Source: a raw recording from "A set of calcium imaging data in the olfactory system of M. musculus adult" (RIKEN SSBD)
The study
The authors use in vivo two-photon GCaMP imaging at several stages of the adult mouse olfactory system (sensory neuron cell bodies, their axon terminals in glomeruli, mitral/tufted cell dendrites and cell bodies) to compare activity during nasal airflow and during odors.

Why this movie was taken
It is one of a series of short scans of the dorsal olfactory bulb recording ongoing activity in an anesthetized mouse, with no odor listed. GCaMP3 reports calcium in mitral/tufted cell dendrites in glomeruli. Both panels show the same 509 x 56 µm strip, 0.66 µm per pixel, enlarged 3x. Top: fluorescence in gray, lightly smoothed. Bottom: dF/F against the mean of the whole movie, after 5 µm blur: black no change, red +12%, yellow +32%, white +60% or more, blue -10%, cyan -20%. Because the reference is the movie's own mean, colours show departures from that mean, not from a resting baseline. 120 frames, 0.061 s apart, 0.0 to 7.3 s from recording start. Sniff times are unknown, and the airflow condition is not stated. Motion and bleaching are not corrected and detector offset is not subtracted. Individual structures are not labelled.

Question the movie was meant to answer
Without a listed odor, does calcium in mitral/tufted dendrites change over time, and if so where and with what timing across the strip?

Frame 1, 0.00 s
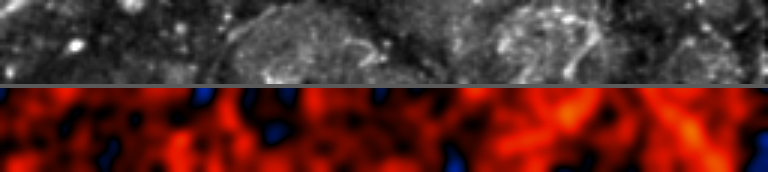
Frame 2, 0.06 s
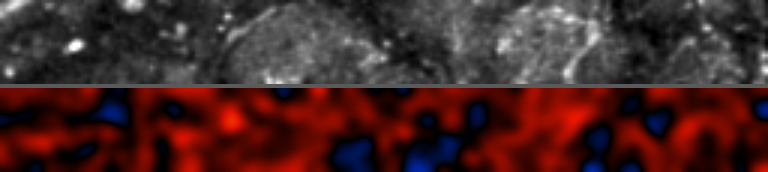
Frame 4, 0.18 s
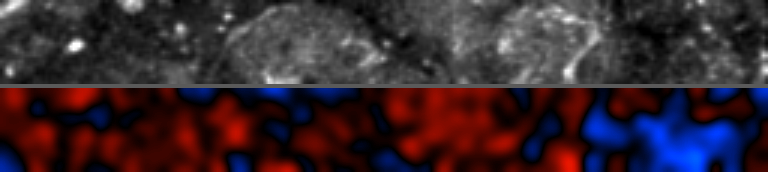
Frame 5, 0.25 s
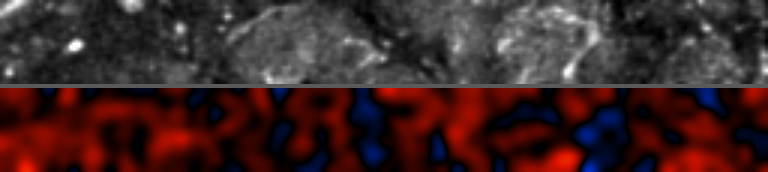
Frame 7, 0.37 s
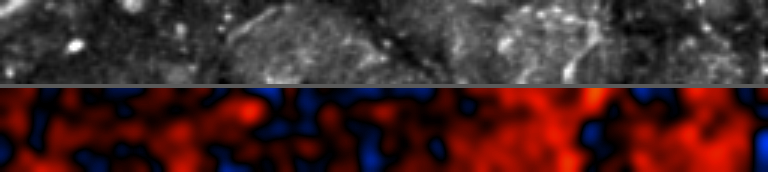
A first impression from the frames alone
A weak opposite-phase zone lies between the in-phase second glomerulus and the non-rhythmic first. Seen: this neuropil is high when the third and second dip (3.93, 3.99, 5.40, 6.01 s) and low when they peak (3.13, 4.78, 5.21 s). The earlier count was opposition in 20 of 20 cycles compared. At 3.93 and 5.40 s the rise spreads over a broad area reaching the first glomerulus's flank. Inference: it may be an out-of-focus glomerulus with later input, or dendrites released from lateral inhibition as the second and third quieten. It is far from the other opposite-phase site at the strip edge, so a local artifact at the image border cannot explain both.

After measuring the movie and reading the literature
A hazy patch pulses opposite to its neighbours
In one recording from an anesthetized mouse with no listed odor, a hazy patch about 50 micrometres wide in the brain's smell centre brightens and dims about three times a second, almost exactly out of step with two neighbouring structures, and whether this is separate late activity or suppression cannot be told from the movie.

First, what could not be tested: there is no depth stack, calcium-insensitive channel, breathing trace or inhibition block, so the cause is open. No other strip shows the effect (0 of 2).

What is seen. In this strip of olfactory bulb the second and third glomeruli pulse together at 2.85 Hz, a plausible but unmeasured breathing rate. Between the first and second lies a hazy patch, about 53 by 44 µm, cut by the strip's top edge, that does the opposite. Its swing is 3.4-3.7%, equal to the second glomerulus and a fifth of the third. It covers 417 pixels; tuning the same analysis to 38 wrong frequencies never gave more than 68. After correcting for the row-by-row scan it sits 176 degrees from the third glomerulus (CI 164-187), with the second at -5. The claimed 20 of 20 opposed cycles is 18 of 20 on single frames, or 21 of 21 with a fit to each cycle. The spread to the first glomerulus is not rhythmic.

Could processing have made it? The movie-mean reference did not: undivided fluorescence and the separate colour panel show the same lock. Sideways motion does lock weakly, but predicts about 0.2% or less. Whole-field focus change is unlikely: 16 of 16 bright spots at the left stay steady, and detail contrast there does not pulse although injected blur is detected. A focus shift confined to the patch is not excluded; detail within it does pulse, as real brightening would also cause.

What it may be. I favour part of a slightly out-of-focus glomerulus with its own timing (about 58%). The modulation follows local brightness and includes a visible process. Its strength is unrelated to the third glomerulus, whereas the equally weak second glomerulus covaries with it. Of 12 rhythmic zones in three strips, two are antiphase (this patch and the strip edge) and three lag a quarter cycle, so timing does differ between places. Against this, the patch lacks the fast-rise shape of its neighbours and shows a narrow dip at their peak, which leaves suppression at about 25%.

What is known. The nearest paper I opened reports odor-free sniff-locking with phases that diverge between tufted and mitral cells; clean-air suppression is also in print. The probable source, on phase coding, could not be read. What remains is one clear example of a half-cycle zone beside an in-phase glomerulus, a new case of a known kind.

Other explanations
1. Inhalation-locked suppression of ongoing activity, lateral or feedforward (about 25%). For: narrow dip when G3 peaks; 176 deg; clean-air suppression is in print. Against: dip depth does not scale with G3, and the shape is not G3's mirror image. With 21 cycles this does not exclude it.
2. Breathing-linked focus shift confined to this patch (about 14%). Against: 16 of 16 bright spots left of column 132 do not lock (signal/noise 1.6 or less); fine-detail contrast does not lock in the left third (0.2%) or G1 region (0.5%), while an injected whole-field blur gave 6-9% there. For, and not excluded: fine detail inside the patch locks at 3.2%, 135 deg, as expected both from a local focus shift and from real brightening of a process (G2 and G3 detail also follows their brightness). Sideways motion does lock weakly: 0.024 px in columns 66-132 and 0.012 px in 206-256, signal/noise 4-5. At about 8% per pixel this predicts about 0.2% or less, over ten times too small.
3. Display, scan or detector artefact (about 2%). Colour and gray panels, both derived from the same recording, lock at the same phase (155 and 154 deg), and so does absolute fluorescence without the dF/F division.
4. Haemodynamic dimming (about 1%): it follows fluorescence rather than the dark band.

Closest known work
Nearest opened: PMC7378796. Odor-free sniff-locking in anesthetized mice, imaged with GCaMP6f; tufted and mitral cells diverge in phase. Same: rhythm-locked, divergent phases without odor. Differs: cell bodies and sensory axons, not adjacent dendritic zones. What is left as new is only this example: one half-cycle dendritic zone beside an in-phase glomerulus.
PMC6597857 (opened): M/T cells can show phasic suppression linked to clean-air inhalation. Differs: single cells, artificial inhalation.
PMC8059884 (opened): occasional inhalation-locked glutamate decreases in a glomerulus, attributed to clean air. Differs: glutamate sensor, odorant trials.
PMC8578712 (opened): M/T suppression persists after blocking presynaptic inhibition. Differs: odor-evoked.
PMC13116878 (opened): airflow-linked basal glomerular activity. Differs: no cycle phase in the passages read.
PMC3610170 (opened): sniff-triggered M/T imaging; no antiphase glomeruli in the passages read.

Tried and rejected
- Sideways motion: locks weakly but over ten times too small.
- Whole-field focus change: absent in detail contrast at left and G1; injected blur detected. Patch-only focus shift not rejected.
- dF/F division, colour map, saturation: same lock in absolute fluorescence and colour panel; 0.05% saturated.
- Row scan delay: about 2 deg per row, corrected; antiphase remains.
- Chance patch somewhere in the strip: 417 vs at most 68 pixels.
- Spread to the first glomerulus as rhythmic: rejected.
- Mirror image of G3: second harmonic fits neither inversion nor an ordinary transient.
- Locating the strip in movie 34: sub-windows disagreed.
- Antiphase patch in movies 29 and 54: none.

